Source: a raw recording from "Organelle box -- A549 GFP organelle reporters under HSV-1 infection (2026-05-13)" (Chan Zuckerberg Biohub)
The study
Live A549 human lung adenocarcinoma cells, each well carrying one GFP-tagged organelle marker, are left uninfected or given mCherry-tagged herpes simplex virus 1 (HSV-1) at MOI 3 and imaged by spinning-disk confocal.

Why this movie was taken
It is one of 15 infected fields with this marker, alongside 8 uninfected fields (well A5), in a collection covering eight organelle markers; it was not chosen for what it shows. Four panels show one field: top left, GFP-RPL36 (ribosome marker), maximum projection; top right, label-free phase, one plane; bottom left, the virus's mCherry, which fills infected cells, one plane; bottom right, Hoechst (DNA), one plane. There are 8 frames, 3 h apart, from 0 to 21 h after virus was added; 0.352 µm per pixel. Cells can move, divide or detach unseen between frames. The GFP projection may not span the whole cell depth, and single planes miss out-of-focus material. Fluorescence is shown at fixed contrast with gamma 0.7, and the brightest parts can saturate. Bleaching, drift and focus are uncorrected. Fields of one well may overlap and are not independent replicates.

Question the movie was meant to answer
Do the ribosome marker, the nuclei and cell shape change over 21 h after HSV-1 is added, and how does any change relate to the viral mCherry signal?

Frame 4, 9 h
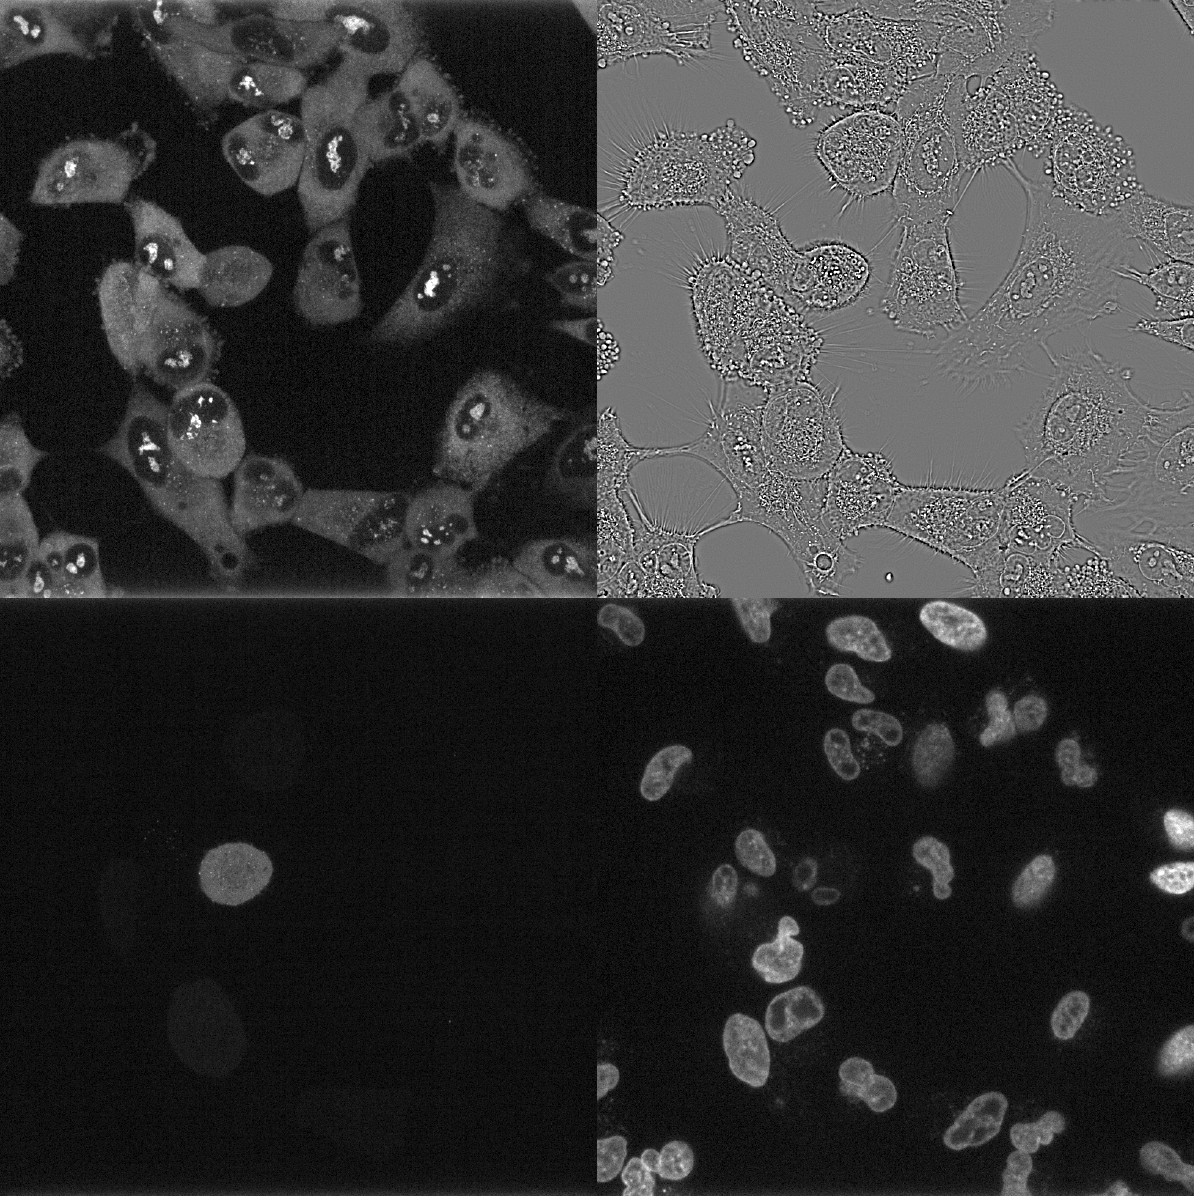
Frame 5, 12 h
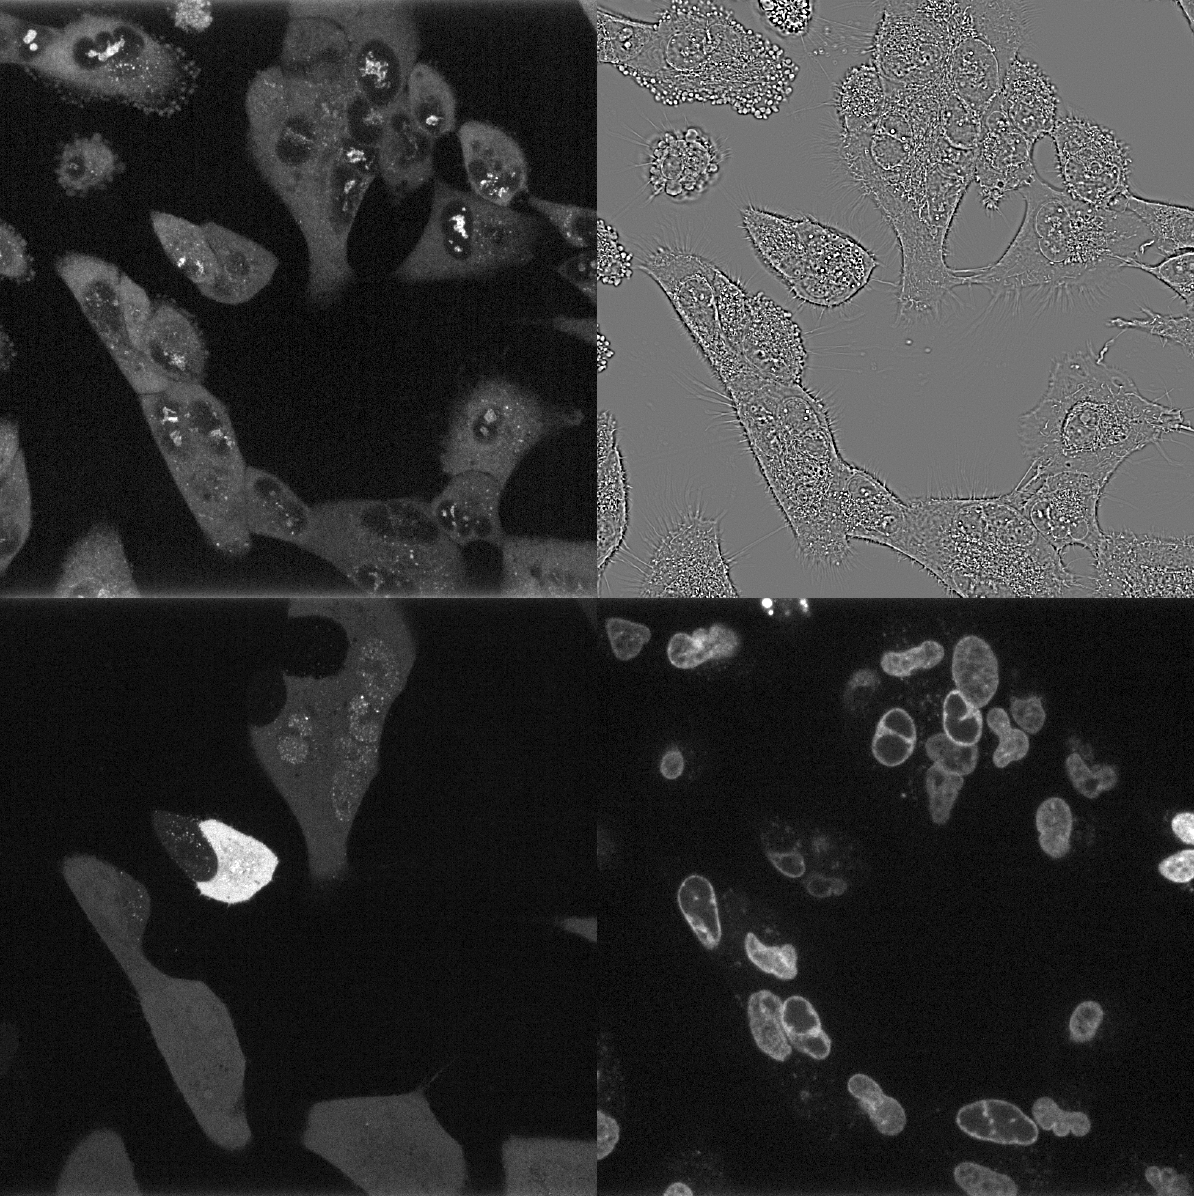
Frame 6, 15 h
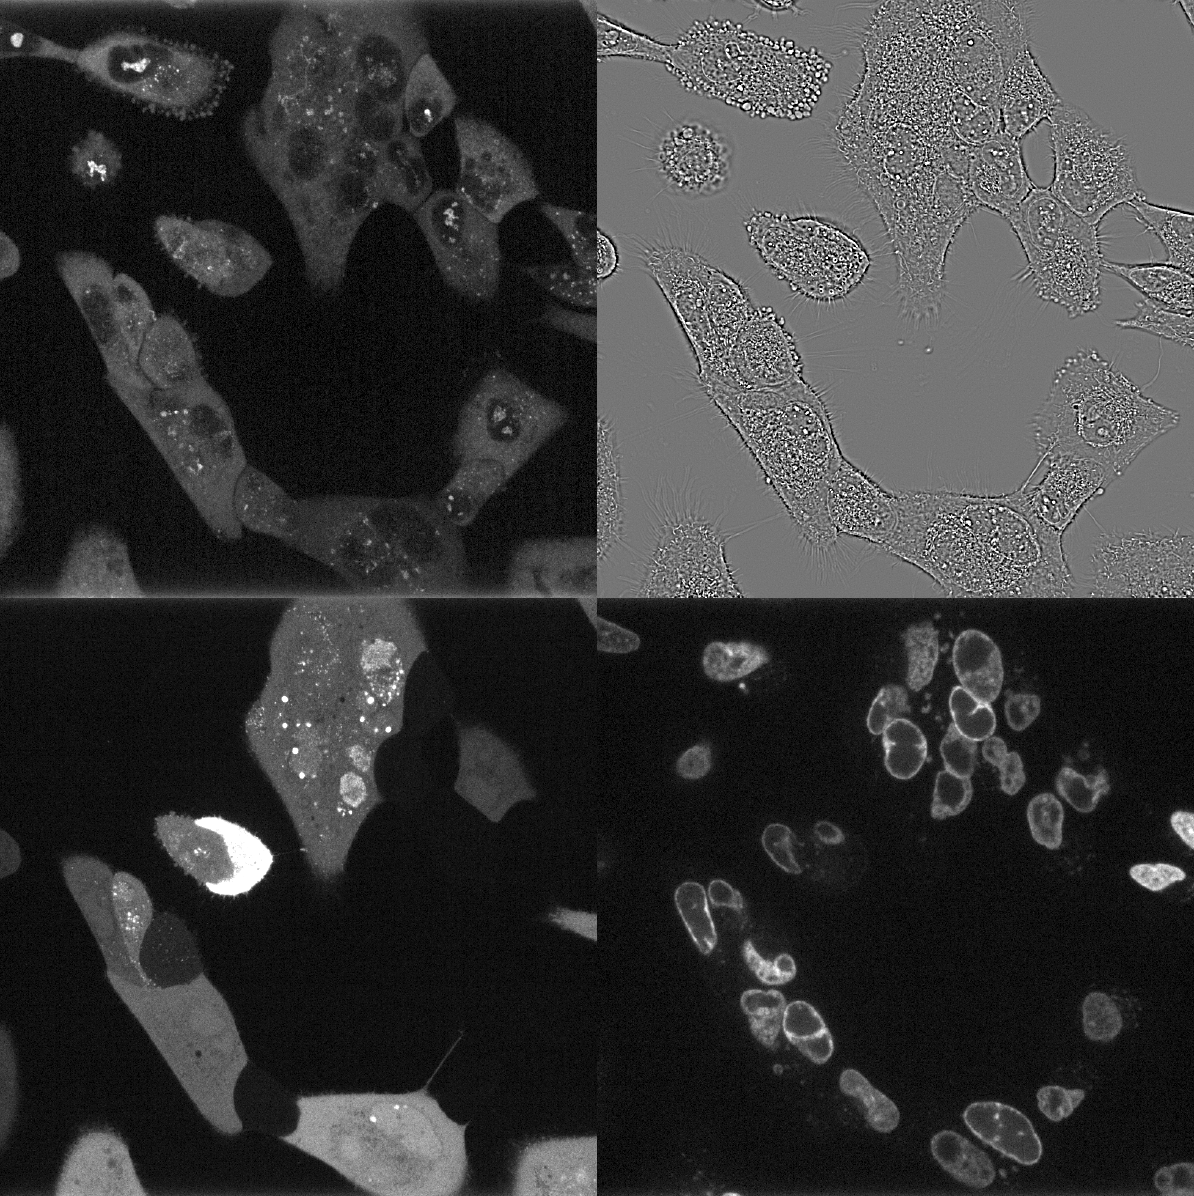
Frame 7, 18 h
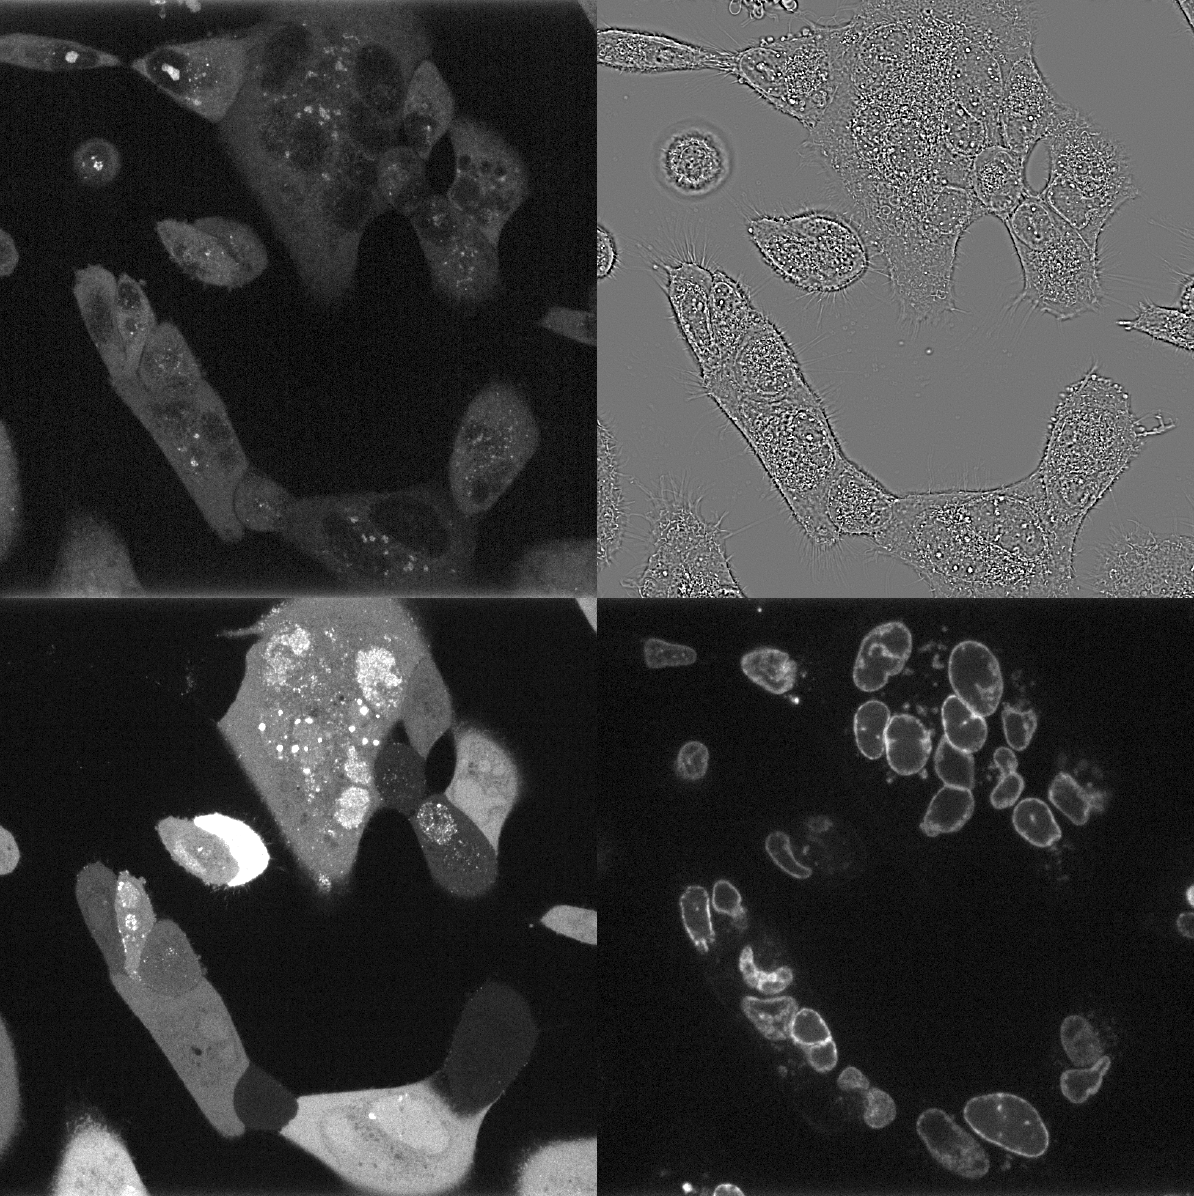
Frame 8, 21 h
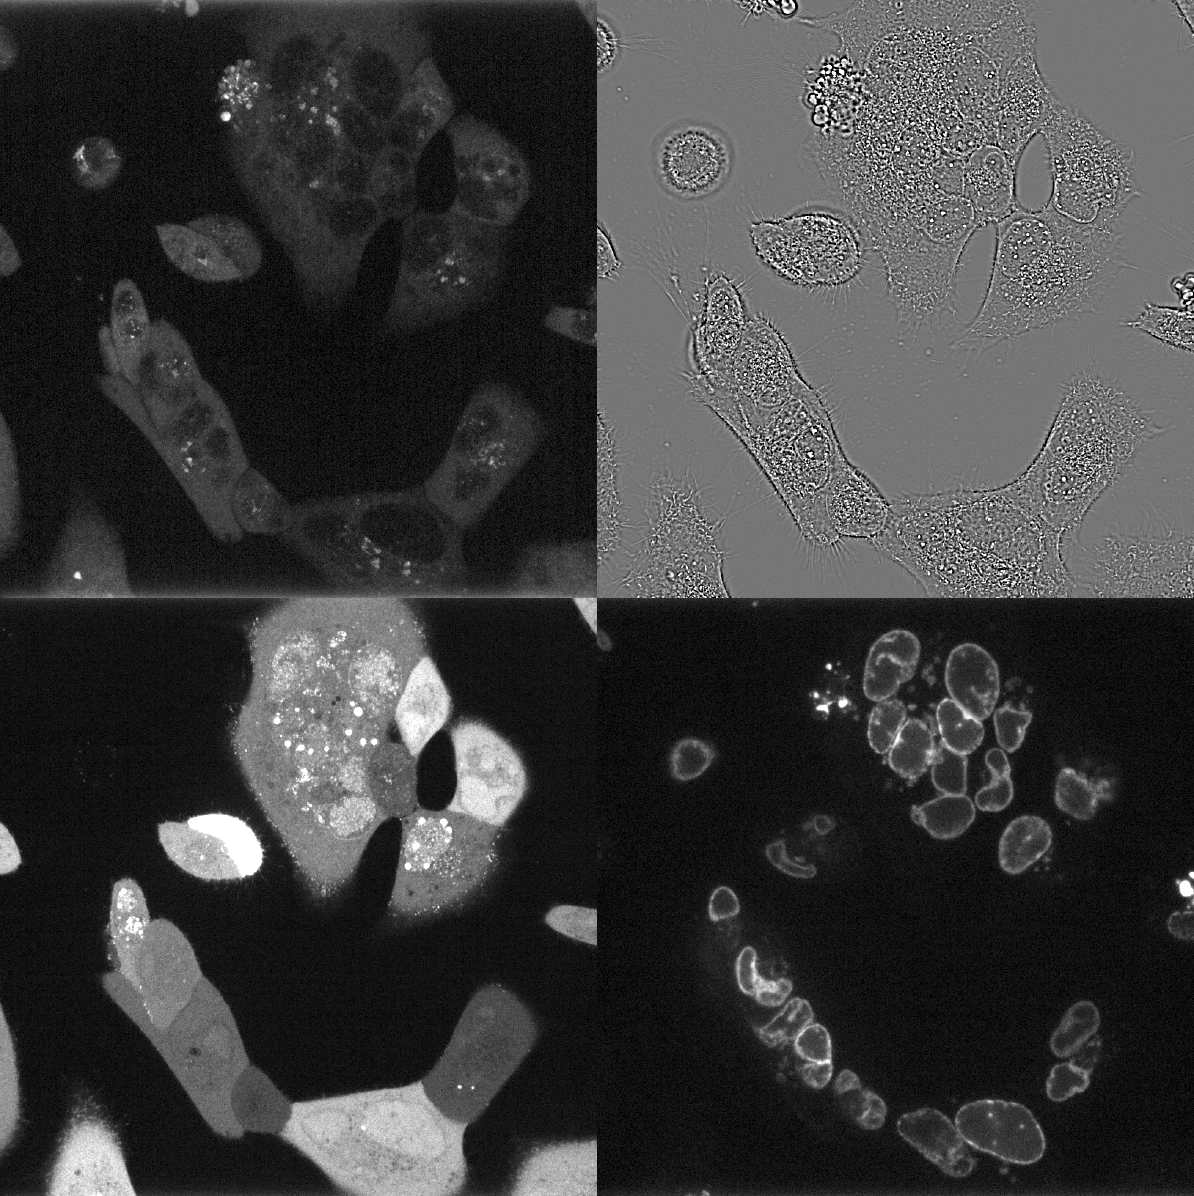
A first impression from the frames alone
Fusion between infected cells is selective: some contacts open, while others stay sealed for hours although both partners are infected. Seen: the top territory excludes mCherry from two neighbours at 12 h and has become one continuous mCherry-positive area by 15 h. The brightest cell and its neighbour keep a knife-sharp mCherry step from 12 to 21 h, although the neighbour gains mCherry and has a hollow nucleus. The lowest bright cell and the right-hand cell also stay separate while touching at 18-21 h. Known: HSV-1 fuses cells through gB, gD and gH/gL, and wild-type strains usually fuse cells little. Inference: infection of both partners plus contact is not sufficient. Differences in surface glycoprotein, in receptor loss after infection, or in a syncytial variant within the stock could decide which contacts open.

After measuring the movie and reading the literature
Some infected-cell borders open, most stay shut
In one field of lung cancer cells given herpes simplex virus 1, two of nine followed cell contacts merged between 12 and 15 h and the other seven kept different levels of the viral red protein up to 21 h; whether this is a choice or just rare, chance fusion cannot be told.

The central tests of this claim cannot be run here: no membrane dye, photobleaching, receptor stain or virus sequence. What can be counted is whether mCherry differs across a contact, frame by frame.

In the main field, 2 of 9 contacts with a step at 12 h were level by 15 h. The other seven stayed stepped, and none of 15 later contact-intervals opened. The two openings are the dark patches in the top territory: 7 and 9 at 12 h, 208 and 216 against 205 at 15 h, with no resolved step left and nuclei still in place. Fusion is the likely reading, but the second patch still differs 1.3-fold in one test, and GFP gives no support because it already matched at both borders at 12 h.

The named sealed borders are real. The brightest cell and its neighbour differ at every time from 12 to 21 h, although the bright side is clipped from 15 h. The lowest bright cell and right-hand body read 605|45 and 584|167. Two of six sealed dim cells rose past their partners (21|185 to 654|394; 58|242 to 356|256) with the border intact. They must make their own viral reporter, so infection on both sides plus contact was not enough for fusion in those hours. For the other four, slow leakage remains possible.

Selection is a different matter. Early opening against late (2/9, 0/15) gives p = 0.13, and dim against brighter partners (2/13, 0/11) gives p = 0.28. Of eight contacts with a dim partner at 12 h, six stayed shut. Rare fusion at about 8% per contact per 3 h fits these counts. Loss of nectin-1 after infection (another cell type) is plausible but untested.

Seven of ten contacts in three other fields of the same well still show a step at 21 h; three are too closely matched to judge. Equal levels hide borders, as two contacts that regained a step show. The control has no mCherry, so it cannot test this.

Projection cannot make the mCherry borders, which come from one plane, but one plane can miss overlap, and 3 h gaps can hide movement. GFP is a projection, and its differences may partly reflect thickness. Display clipping affects only the brightest cells.

The nearest paper opened, PMC5962101, already describes rare HSV-1 fusion and partner preferences of syncytial mutants. What remains is a small time course of single borders, a new case of a known kind. Two-colour cells with a membrane dye, imaged every few minutes, would separate refusal from chance.

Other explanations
1. Declining susceptibility: a partner with its own infection loses usable receptor (about 27%). For: both openings are at 12-15 h with nearly mCherry-negative partners; nectin-1 is gone from the surface by 5 h in infected keratinocytes. Against: of 8 contacts with a dim partner at 12 h, 6 stayed sealed; at 15 h, 0 of 5 opened; two dim cells seem to fuse later; the counts do not reject chance.
2. Contact geometry or junctions (about 10%). For: the brightest pair is rounded and interlocked; one plane does not show contact area. Against: several sealed borders look broad and lateral. Not measured.
3. Syncytial variant in part of the stock (about 5%). For: bodies differ in punctate or smooth mCherry. Against: both types include multinucleate bodies. Not testable.
4. Openings are cell movement or overlap, not fusion (about 8%). For: mCherry is one plane, 3 h gaps, GFP does not confirm, second opening is borderline in a check. Against: nuclei remain at both sites inside mCherry-positive cytoplasm.
Slow leakage across 'sealed' borders is excluded as the sole source only for the two overtaking cells. Inference: a wide pore should level a soluble protein well within 3 h.

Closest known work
Nearest opened: PMC5962101 (passages). It states that fusion is rare in HSV-1 infection, that gK syncytial mutants prefer infected partners and gB mutants uninfected neighbours, and that salubrinal-induced fusion rises with MOI. Same: incomplete fusion that depends on partner state. Differs: Vero cells, population counts. Left as new: only the time course of individual borders in A549 cells, with no new mechanism.
PMC10950026 (opened, passages): nectin-1 lost from the surface by 5 h, superinfection exclusion follows; about entry in keratinocytes, not cell fusion.
PMC4810564 (opened, passages): exclusion of a second virus by 2 h, independent of new gD; entry, not fusion.
PMC8472851, PMC13556964, PMC8505007: opened, passages; no border-by-border data seen.
PMC515402 (1976 fusion kinetics): could not be opened; a lead that might contain this.
PMC12499918: not opened, abstract only, evolution to syncytial plaques.

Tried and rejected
Rejected after the contact count: my draft claim that openings cluster early (p = 0.13) and that GFP levelling confirms fusion (GFP already equal at the borders at 12 h). Partner mCherry as a predictor: not supported (2/13 against 0/11). Automatic territories merged equal bodies and split punctate ones. Hoechst rim/centre: main median rose 0.15 to 0.64 against control 0.15 to 0.28, but clustered nuclei were mis-segmented, so individual infection state is not certified by it. Left-body points in a check fell off the cell. Fit widths at curved borders run 0.2-10 µm and are not used as sharpness. A step cut of 1.25 gives false 'none' calls when levels match.

